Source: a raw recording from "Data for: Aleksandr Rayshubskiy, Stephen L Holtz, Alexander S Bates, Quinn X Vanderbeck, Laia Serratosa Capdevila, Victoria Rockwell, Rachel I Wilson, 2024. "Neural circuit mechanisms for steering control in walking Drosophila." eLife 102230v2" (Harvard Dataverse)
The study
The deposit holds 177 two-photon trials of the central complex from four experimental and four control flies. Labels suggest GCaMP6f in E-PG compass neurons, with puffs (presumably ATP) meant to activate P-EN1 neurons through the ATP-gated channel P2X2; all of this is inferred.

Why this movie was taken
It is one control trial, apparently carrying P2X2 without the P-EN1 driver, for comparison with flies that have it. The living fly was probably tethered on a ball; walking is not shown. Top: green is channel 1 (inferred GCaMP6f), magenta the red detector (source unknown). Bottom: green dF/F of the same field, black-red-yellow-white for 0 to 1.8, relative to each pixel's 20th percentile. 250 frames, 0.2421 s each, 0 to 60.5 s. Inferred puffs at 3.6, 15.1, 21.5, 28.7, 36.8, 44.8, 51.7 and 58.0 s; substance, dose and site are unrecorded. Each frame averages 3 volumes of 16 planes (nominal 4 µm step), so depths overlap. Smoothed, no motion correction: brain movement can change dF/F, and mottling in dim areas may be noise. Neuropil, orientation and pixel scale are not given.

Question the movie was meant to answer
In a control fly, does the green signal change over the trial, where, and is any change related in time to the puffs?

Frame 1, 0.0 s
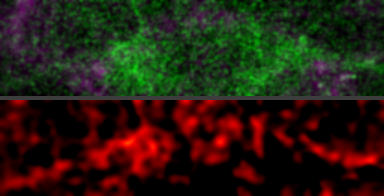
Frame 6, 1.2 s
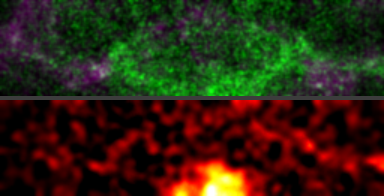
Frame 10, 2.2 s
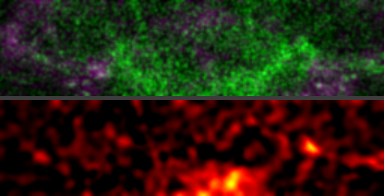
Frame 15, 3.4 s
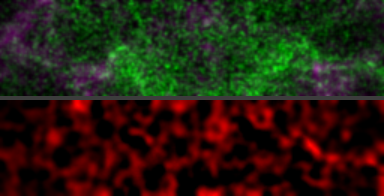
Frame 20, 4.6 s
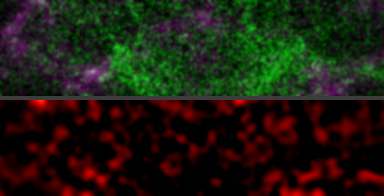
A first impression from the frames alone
Probable E-PG activity returns to one sector with near-clockwork regularity. Seen: the kymograph shows 12 discrete bursts with near-baseline gaps. Their approximate centres are 1.8, 8, 15, 20, 24.5, 29, 35, 39, 44, 49, 53.5 and 57.5 s, so intervals are only about 4 to 7 s, and the sequence continues through eight irregularly spaced inferred puffs. Known: a compass bump follows heading, and voluntary turning would usually give irregular revisits. Inference: something nearly periodic may drive the bump, such as a rotating visual scene, sustained circling or left-right oscillation, or an internal rhythm of the ring circuit. One revolution per 5 s would be about 72 degrees per second, but complete revolutions are not established. Twelve events are few, and the hidden arc prevents a phase measurement.

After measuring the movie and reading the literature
Fly compass signal revisits one spot every 5 seconds
In one fly, activity in the brain's compass returned to the same place about every five seconds, 12 and 11 times in two one-minute recordings; the fly was probably turning, but its walking was not available and the form of the movement is unresolved.

The decisive tests, ball rotation and visual display, cannot be run on these movies, and the test for complete one-way revolutions did not support them. What remains is a regular revisit of unknown cause.

Compass (E-PG) neurons carry a bump of activity that moves around the ellipsoid body as a fly turns. Here the signal, inferred to be that bump, returns to one sector at the cropped lower edge of the ring. The first reader's count is right: 12 bursts in 60 s, mean interval 5.09 s, coefficient of variation 0.18, with intervals shortening through the trial. 'Near-clockwork' is too strong. Random waits with a dead time give 0.36-0.53, and a diffusing bump in a toy model almost never matches.

Image processing is unlikely to have made the bursts. Raw green doubles, side red does not rise, and in-plane shifts do not follow. Averaging to 0.24 s per frame cannot create a 5 s period from bursts lasting 1-2 s. Axial motion was not measured. Depth overlap and the cropped ring do limit what can be said about the path. The eight puffs do not set the timing.

The pattern repeats in 1 of 5 other movies, trial 11 of the same fly (11 bursts, mean 5.47 s, variation 0.14). Three movies from two other flies lack it and one is too dim. It belongs to one animal or session.

Its form is unresolved. The right arm is brighter after a visit than before the next in 21 of 21 cycles, or 20 of 21 with the burst excluded, as one-way passage predicts. But once the sector's recent past is regressed out this drops to 9 of 21 (13 of 21 with the burst excluded), so slow indicator decay or scatter could contribute; the regression would also hide true propagation. The left side should light late in each cycle under one-way circling, yet did so in 7 of 21. Decoded winding was positive but not significant, p 0.09 and 0.30, and smaller than the visit count. Within-burst slopes are mixed. Swings or mixed-direction turning are therefore at least as likely as circling.

The source paper says the bump often moves spontaneously in controls and analysed only trials with a stable bump. The nearest known work, Turner-Evans 2017, shows the bump following heading in darkness. Only the regular revisits in one fly are left as new, and steady turning would make them ordinary. An internal rhythm is not excluded and has no support.

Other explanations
1. Back-and-forth or mixed-direction turning (about 45%, within the 80% above). For: mixed slopes, left peaks late in only 7 of 21 cycles, non-significant winding. Against: right arm early in 21 of 21 cycles, unless decay explains it.
2. One-way circling (about 35%). Evidence as above.
3. Imposed rotating scene (about 6%). Intervals jitter and drift; Methods passages read name no display for this experiment, which is not proof of none.
4. Internal ring rhythm without turning (about 6%). Untested; no ball data.
5. Puff-driven (under 3%): 12 bursts against 8 puffs, no phase lock.
6. Axial motion, bleed-through or display (under 5%): side red, shifts and raw green argue against, but axial motion was not measured directly.

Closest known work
PMC5440168, Turner-Evans 2017 (passages opened), is nearest: the E-PG bump moves around the ellipsoid body as the fly turns in darkness, with drift. Left as new: only the near-periodic revisits in one fly; none was found in passages read.
PMC12279373 (passages opened): same data and spontaneous bump movement in controls; no regularity reported in passages read.
PMC10881393, PMC10881397 (passages opened): heading and goal signals with a bar; no periodic revisits found in passages read.
PMC13641763 (passages opened): ant model with lateral accessory lobe oscillators giving rhythmic turning; a lead for the swing rival only.
PMC9178272, PMC13167111 (abstracts only): individual left-right turning biases; a lead only.

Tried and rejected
Puff lock (none). In-plane motion and red artefact (rejected). One-way full rotation: not supported by decoded winding, left-side timing (7 of 21 late) or lag regression (9-13 of 21), so my earlier claim that indicator decay was ruled out is withdrawn. The average phase order across sectors cannot separate rotation from decay plus mixed-direction passes. Decoding was undefined for fly 02 trial 03. Best-block search: other movies also reach autocorrelation peaks near 0.5-0.7, but with few events, slow drift or dim noise and no deep trough (about -0.6 in fly 01); isolated blocks in other movies reach CV 0.18-0.23. Searches found no report of near-periodic E-PG revisits; they cover open titles and abstracts only.

